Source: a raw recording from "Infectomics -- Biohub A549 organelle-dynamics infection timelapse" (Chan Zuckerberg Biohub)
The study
An archive of live A549 human lung adenocarcinoma cells carrying fluorescent organelle reporters, imaged in 3D over time on Mantis, a label-free and light-sheet microscope, with uninfected, Zika-infected and dengue-infected conditions.

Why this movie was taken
It is one of nine fields of the dengue condition (MOI 5, well B4) with this marker pair; nine uninfected fields come from well C3. The collection records organelles and cell shape during infection; this field was not chosen for what it shows and may be uneventful. Top panel: light-sheet fluorescence, green = H2B (nucleus), magenta = CAAX (plasma membrane). Bottom panel: label-free phase of the same field, one plane. No channel reports which cells are infected. There are 44 frames, 27.9 min apart, from 4.5 to 24.5 h after infection (taking the archive's 'hours post perturbation' as the first frame); virus was added before filming. Scale 0.201 µm per pixel. Fluorescence is a projection that may not span the cells' whole depth, shown at fixed contrast with gamma 0.7; the brightest parts can saturate. Bleaching, drift and focus are uncorrected. Fields of one well may overlap, so they are not independent replicates.

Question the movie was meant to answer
What, if anything, changes in the nuclei, plasma membrane and overall form of A549 cells between 4.5 and 24.5 h after dengue virus exposure?

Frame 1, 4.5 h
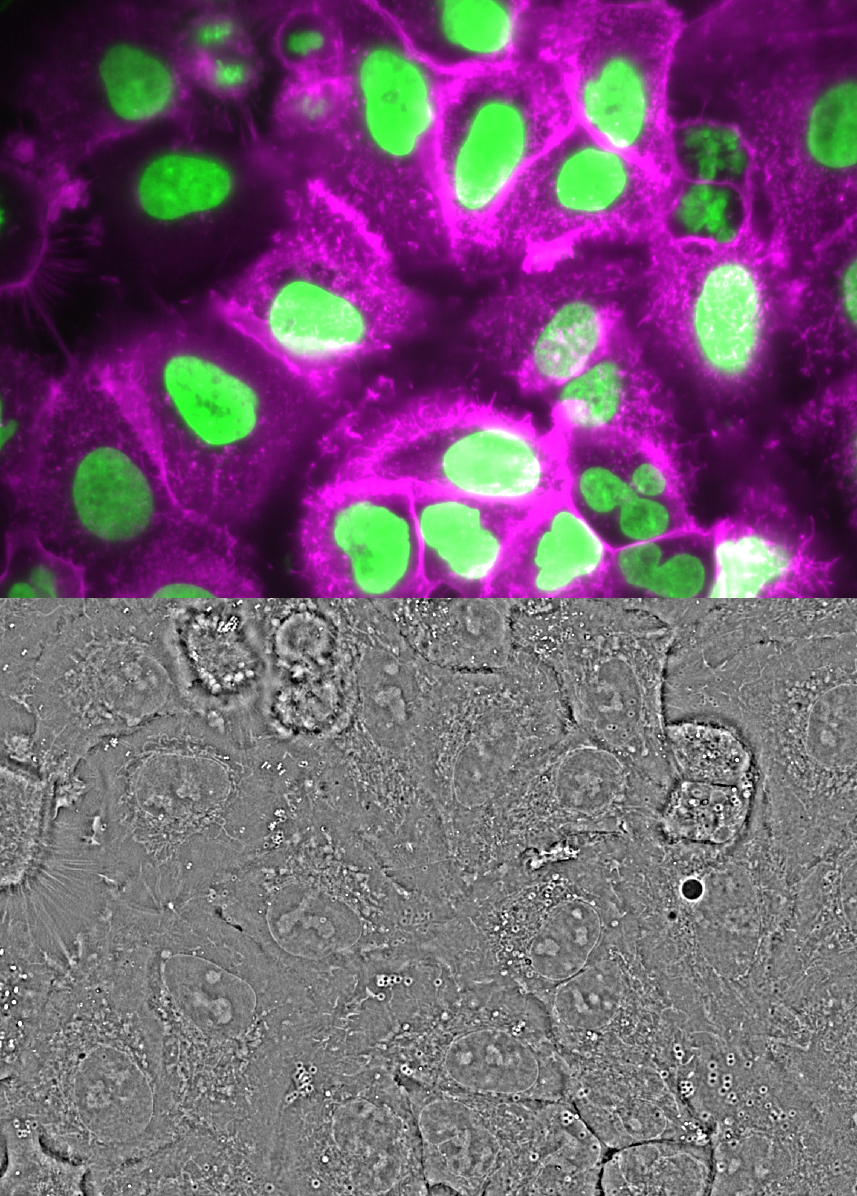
These A549 cells form an adherent epithelial sheet of lung carcinoma origin. H2B, a core histone, marks chromatin, so it reports nuclear shape, mitosis and chromatin collapse. The CAAX tag is a lipid anchor that holds its fluorophore on the inner face of the plasma membrane, outlining contacts, ruffles and protrusions. In other work, dengue enters by endocytosis, fuses from acidified endosomes and replicates on remodelled ER, with new virions usually appearing after roughly half a day or more. Neither marker follows that process directly, so the film can only probe its consequences for division, adhesion, shape and survival.

At 4.5 h most cells look healthy: they are spread thin, with smooth oval nuclei, prominent nucleoli in phase, and membrane brightest where neighbours abut or overlap. The sheet is still cycling. One rounded cell near the top holds two parallel chromatin bars, as in anaphase or telophase, and a compact pair on the right, split by a straight membrane, has clumpy chromatin, probably daughters leaving mitosis. A cell at the left edge trails fine retraction fibres. Lower down, one cell has a nucleus split into three lobes, probably an earlier faulty division, common in this aneuploid line. Nothing here can yet be attributed to dengue.

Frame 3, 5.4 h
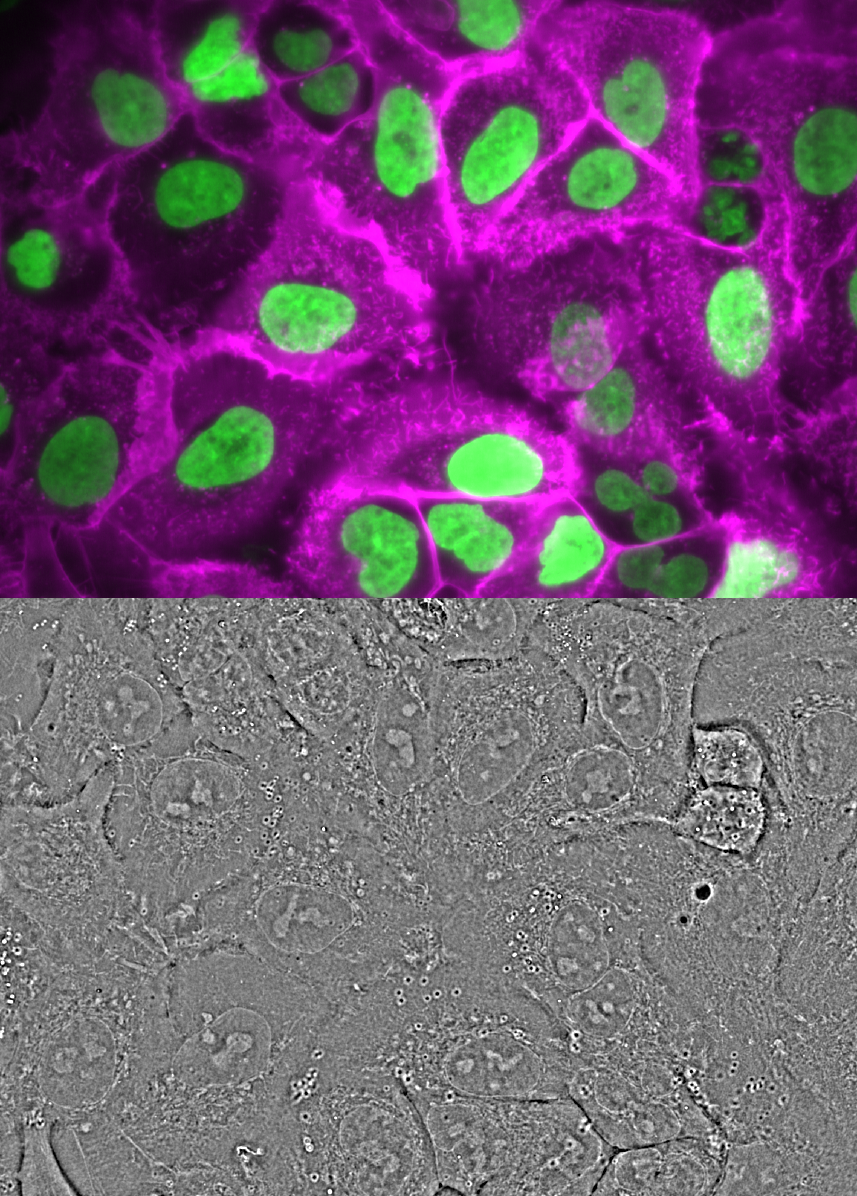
The sheet is still completing divisions and sealing contacts, with no sign of virus-induced damage. The anaphase cell near the top has separated its chromatin into two nuclei, and both daughters are flattening back onto the substrate. The rounded pair beside it also proves to be a recent division: its small nuclei have enlarged on either side of a new membrane. The cell with retraction fibres has spread into the field at the left edge with a compact nucleus, probably also re-spreading after mitosis.

The compact right-hand pair behaves differently. An hour on, it remains rounded with clumped chromatin and a thin process reaches its base, so my reading of ordinary daughters leaving mitosis is now weaker; stalled exit or early damage is possible.

Elsewhere, the central cell keeps ruffling, and neighbouring membranes form fine protrusions in the space between them, consistent with ordinary actin-driven motility. General H2B dimming may be bleaching or focus, so it does not show chromatin loss.

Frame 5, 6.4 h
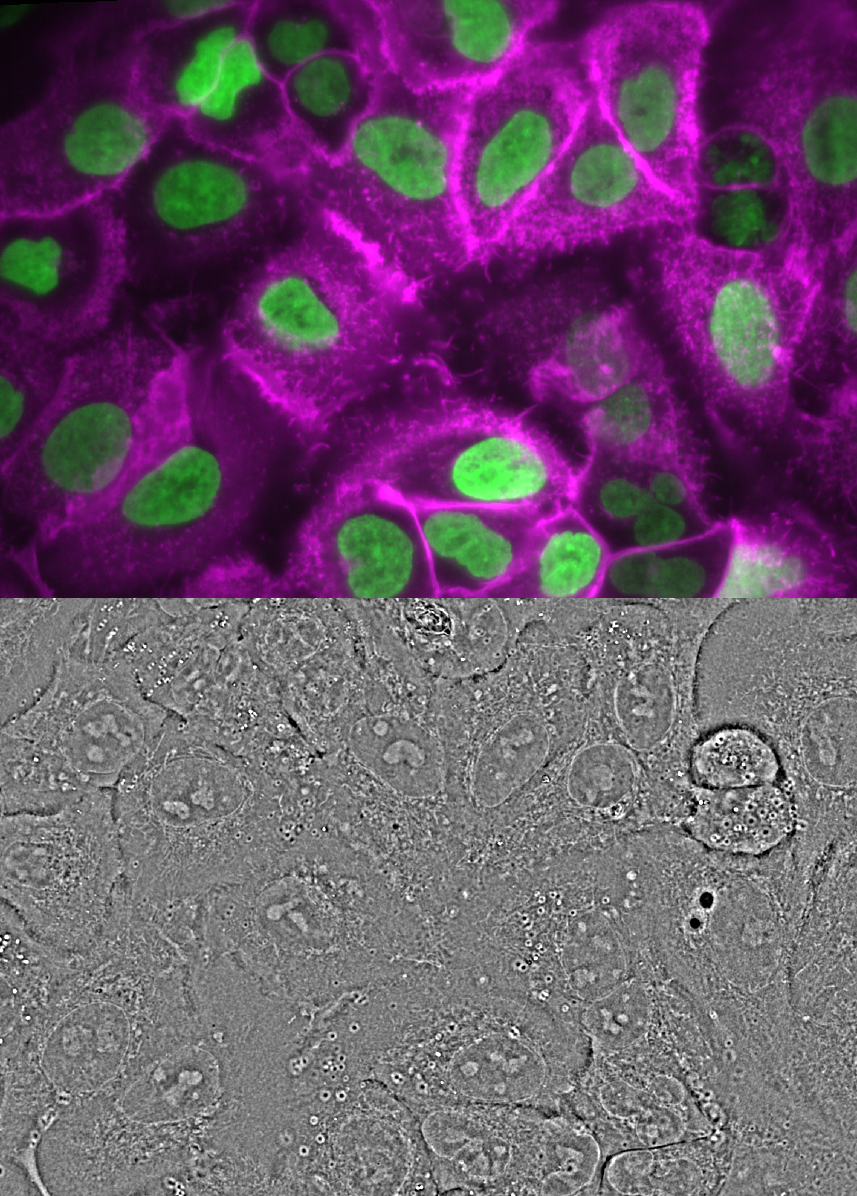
The compact right-hand pair is still not spreading, while the rest of the sheet keeps moving and stays intact. The lower cell pulls in the thin process at its base, shortening it by 5.9 h and almost losing it by 6.4 h, so that process was probably its own tail. Both cells carry round, vacuole-like bodies in phase, already there at 4.5 h and clearest in the lower cell by 6.4 h. Their H2B is a cluster of small rounded lobes that loosens and dims over the hour without fragmenting. Lobes like these are expected when chromosomes decondense separately after an irregular mitosis, so a slow, faulty mitotic exit and early stress both remain possible. The pair was already abnormal at 4.5 h, so dengue is a doubtful cause.

The central cell pushes its lower corner out by about 11 µm between 5.4 and 6.4 h, most of it in the first half hour, while keeping folded membrane on two opposite sides. Its nucleus turns and its outline shrinks from about 195 to 157 µm². Fine membrane strands lie in the space beside it. This is probably actin-driven protrusion and reshaping during migration. The neighbouring nuclei keep smooth outlines and nucleoli, so no sheet-wide cytopathic response is visible.

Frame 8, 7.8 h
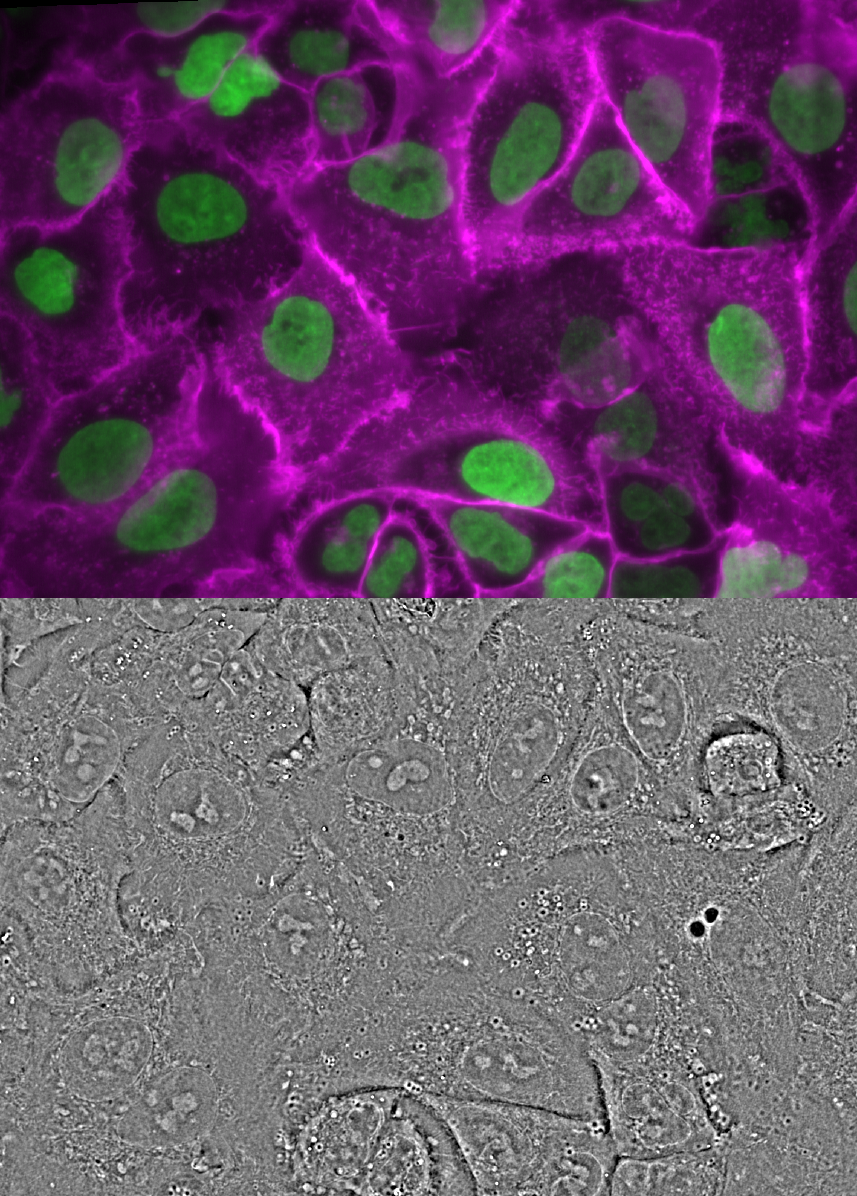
The sheet is still dividing efficiently: a cell at the lower edge goes from an interphase-like nucleus at 6.4 h to two daughters by 7.3 h. At 6.8 h it has rounded up with condensed chromosomes, and CAAX-marked retraction fibres still tether it to its former footprint. By 7.3 h two daughters hold separate, compact chromatin masses, and at 7.8 h they are flattening, with larger, smoother nuclei on either side of a membrane. This cell's spindle, cytokinesis and adhesion machinery therefore work, though its infection status is unknown.

The central cell keeps extending its lower corner, by about another 6 µm, and meets its lower neighbour along a new ruffled edge by 7.8 h. It is therefore still advancing rather than cycling its edge in place. Sharper membrane lines throughout the field at 7.8 h may partly reflect focus.

The abnormal right-hand pair loses its round shape: the lower cell flattens and its vacuole-like bodies become less distinct, while the upper turns angular. Partial re-spreading or collapse could explain this. Patchy H2B keeps damage plausible, but delayed recovery from mitosis fits equally well.

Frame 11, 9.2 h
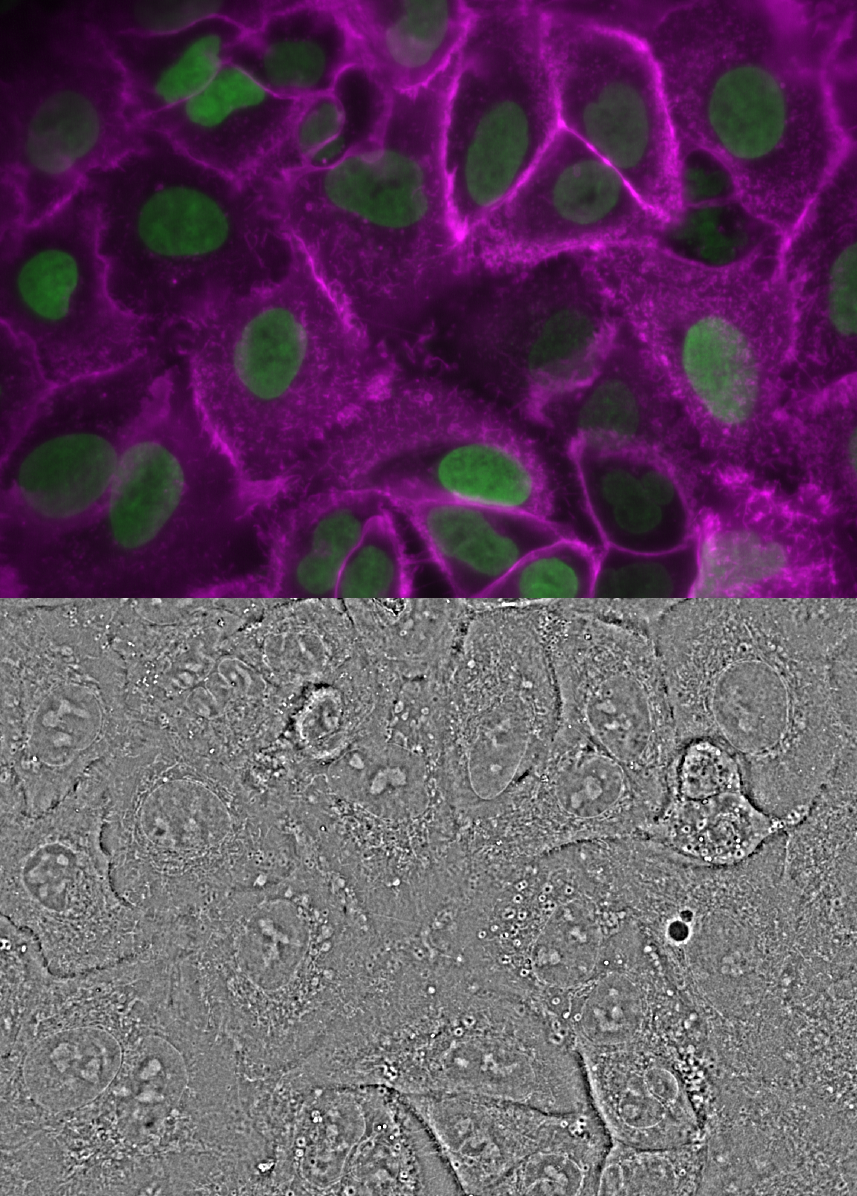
The sheet stays mostly intact, but one recent daughter near the top, the lower cell of the rounded pair seen there at 4.5 h, loses its spread shape. It pulls into a steep-sided block by 8.2 h and is a small, highly refractile rounded body by 9.2 h. Its nucleus shrinks from about 98 µm² at 6.8 h to about 57 µm² at 8.2 h and is still small at 9.2 h, without the bright, condensed H2B expected of mitotic entry. Contraction, early damage or squeezing by neighbours are therefore more likely than division. One cell doing this does not point to dengue.

The abnormal right-hand pair contracts again: the upper cell rounds up and shrinks, and the lower tapers into a process reaching toward its neighbours. The flattening at 7.8 h was therefore not lasting recovery. H2B remains dim and patchy, but neither cell has fragmented.

The lower-edge daughters continue spreading, losing their steep outer margin and rejoining the sheet, so adhesion still recovers after division. At lower right, CAAX becomes coarse and clumped by 9.2 h, probably surface ruffling, though focus may contribute. Most other nuclei remain smooth with clear nucleoli.

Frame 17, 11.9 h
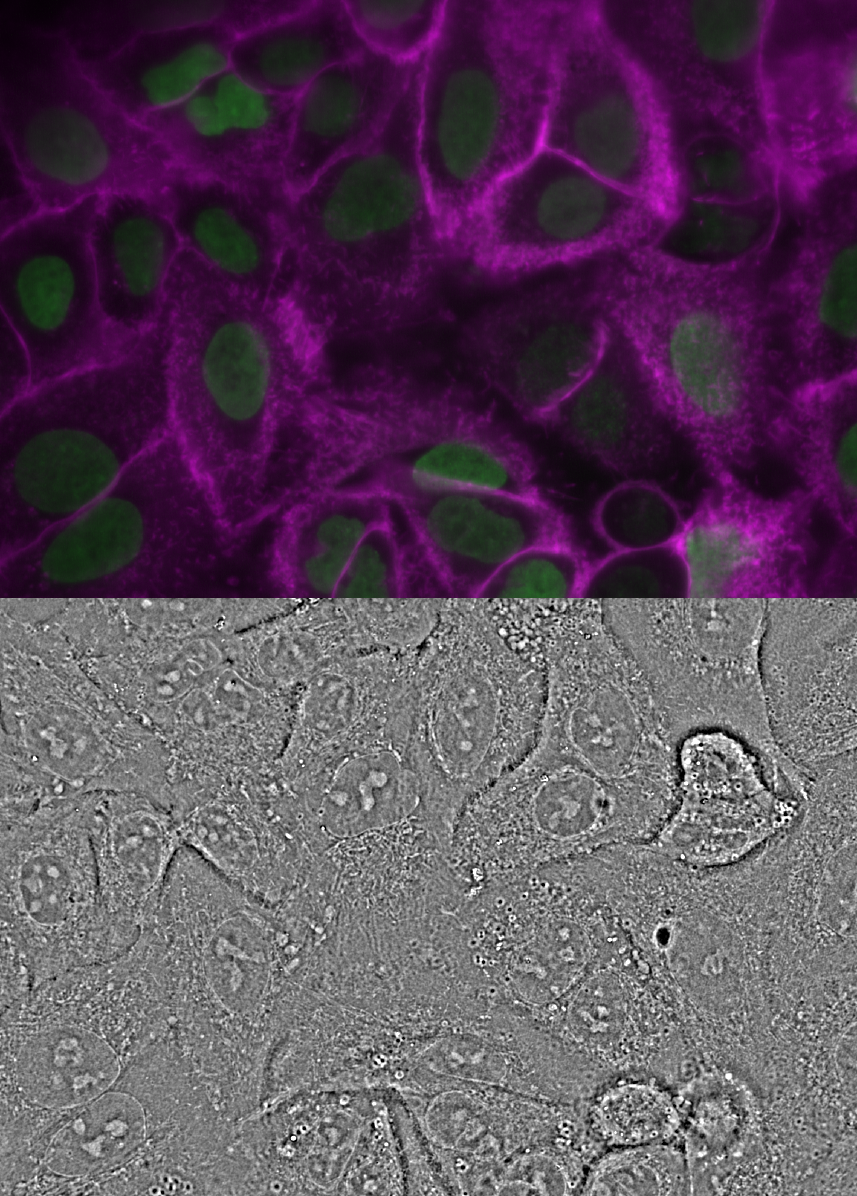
The sheet recovers its contracted daughter and two cells go through mitosis, one of them from an abnormal starting nucleus. Near the upper left, a flat cell at 10.1 h is rounded with condensed chromatin at 10.5 h, has two daughters by 11.0 h, and both have re-spread with smooth, nucleolated nuclei by 11.9 h.

The lower cell with the three-lobed nucleus also divides. Its lobes crowd together by 10.1 h, and at 10.5 h the cell is round with a clumpy chromosome ring, as in prometaphase. By 11.5 h the single large round cell has given way to a smaller round cell and a granular body riding beside it. The first holds a smooth, diffuse nucleus by 11.9 h, as when chromosomes decondense after mitosis. The granular body is probably its sister, although its chromatin is not visible, so uneven segregation remains possible. Both stay rounded. An inherited nuclear defect is a likelier guess than dengue for this slow spreading.

The refractile daughter near the top re-spreads from 9.6 h, so its rounding was temporary. The right-hand pair stays contracted; its lobed H2B draws together into single, still uneven nuclei, without fragmenting.

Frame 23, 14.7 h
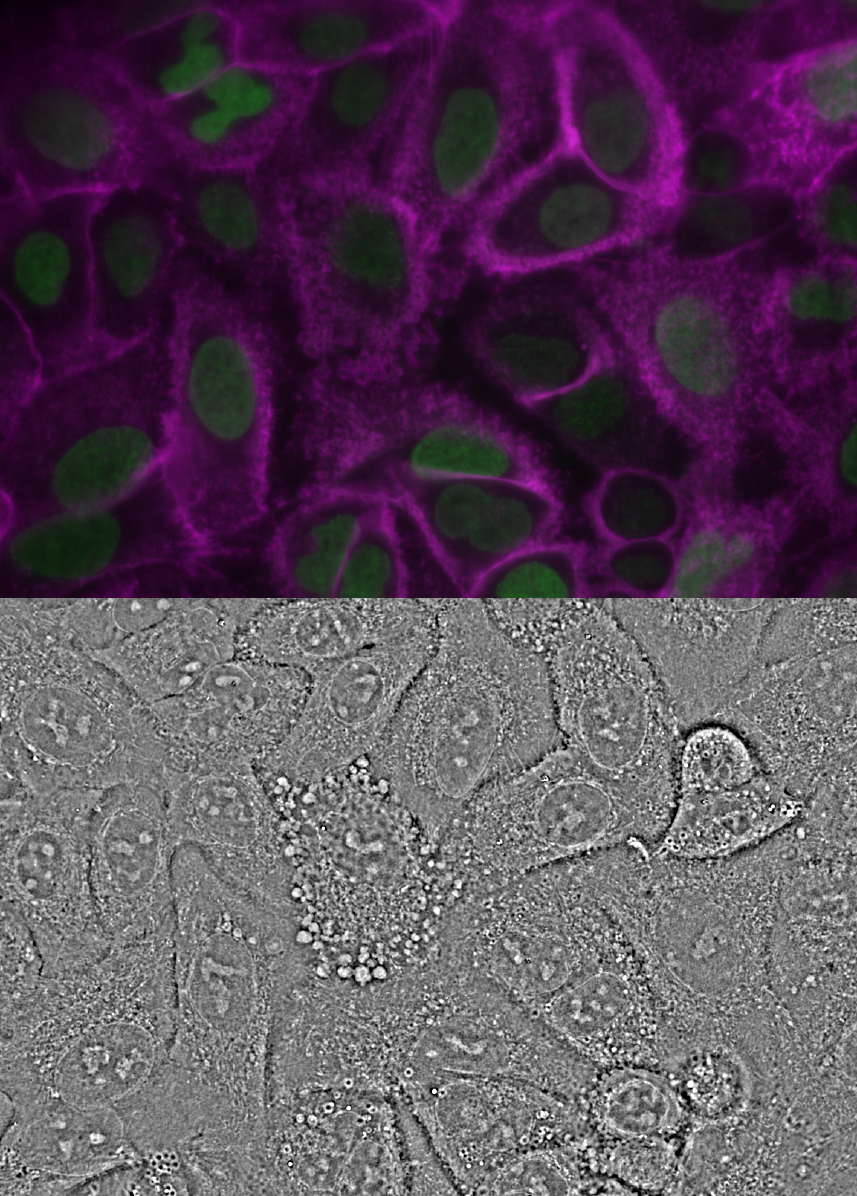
One spread cell in the upper middle of the sheet begins to fail, the clearest new damage so far, while division goes on around it. Around 12.9 h it puts out round, refractile blebs along its lower-left edge; by 13.8 h they ring most of the cell, and by 14.7 h the body is granular and CAAX is ragged at the margin. Blebs form where membrane detaches from the actomyosin cortex and cytoplasmic pressure pushes it out. Its nucleus loses about a fifth of its projected area without bright condensation or fragmentation and keeps its nucleoli, so early apoptosis, lytic death or severe but survivable stress all remain possible. The timing would allow a dengue effect, but one cell cannot show it.

Two more mitoses run at the same time. A right-edge cell rounds with a chromatin plate at 13.8 h and is flattening by 14.7 h. At the lower right edge, the neighbour below the small round cell rounds with clumped chromatin at 14.3 h and is a smaller cell with its own smooth nucleus by 14.7 h. The small round cell above it now shows clear nucleoli, so it is alive after its earlier division; the granular body beside it persists.

The right-hand pair also improves: its lower cell has a single oval nucleus with nucleoli from about 13.8 h, though the upper remains domed.

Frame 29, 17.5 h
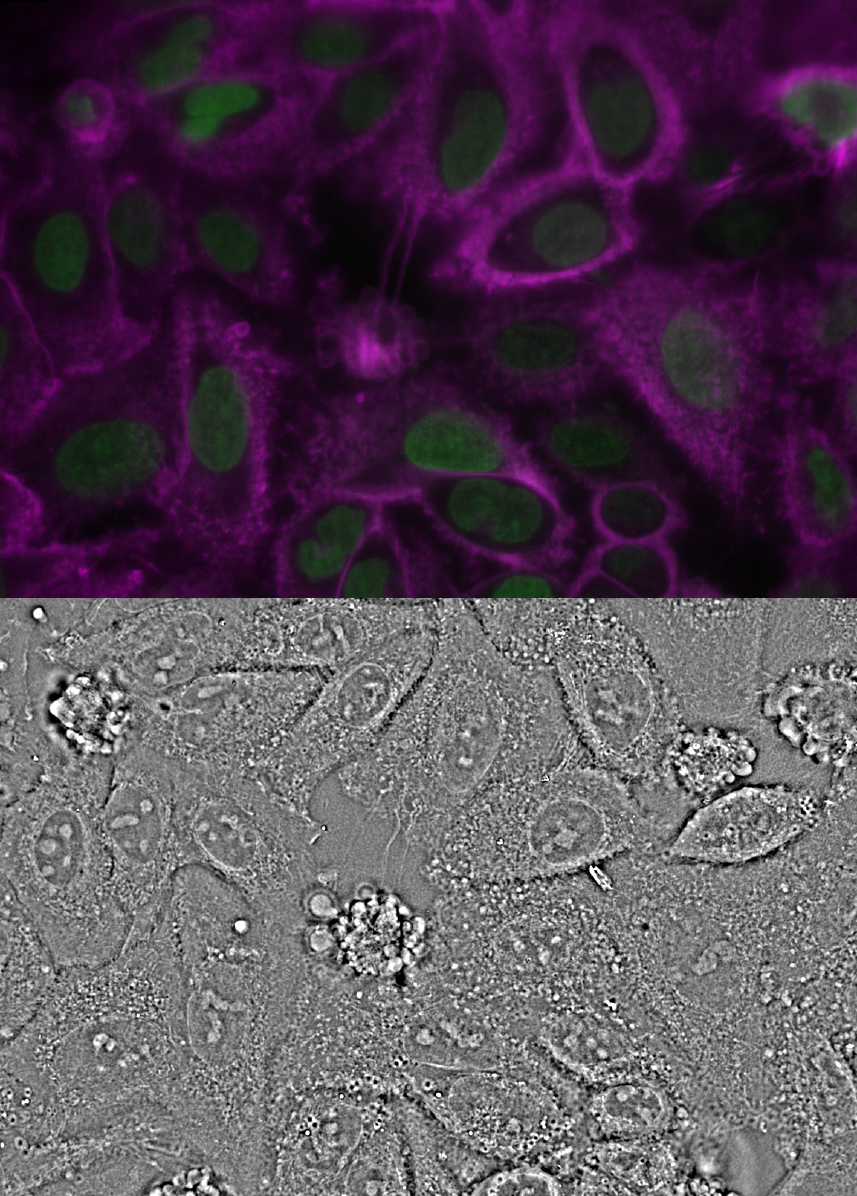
Several cells in the sheet now pass from stress into death within about two hours. The blebbing upper-middle cell holds its footprint until 16.6 h, then by 17.1 h collapses into a knot of blebs. CAAX-marked retraction fibres still tether it, and bare substrate opens behind it. This slow blebbing followed by abrupt detachment fits actomyosin contraction as adhesions fail, probably apoptosis. An upper-left cell that was still flat at 15.2 h has balled up by 15.7 h around a shrunken H2B mass, suggesting chromatin collapse. The CAAX-bright cell at lower right pulls off its footprint by 16.1 h, leaving fibres and bare substrate, and blebs appear at the field edge by 16.6 h. The upper cell of the abnormal pair grows small blebs from 15.7 h and is blebbed all over by 17.5 h, as is a CAAX-bright cell at the upper right edge; a blebbed body also appears at the lower left edge. The pair's lower cell survives as a spindle with a nucleolated nucleus.

Division continues: a right-edge cell rounds with condensed chromosomes at 15.7 h and is re-spreading by 16.1 h. Most nuclei remain smooth and nucleolated. Uninfected fields filmed the same way show no such cluster by 17.5 h, which makes a dengue effect more plausible and light alone less so. Infected cells are not labelled, and a difference between wells remains possible.

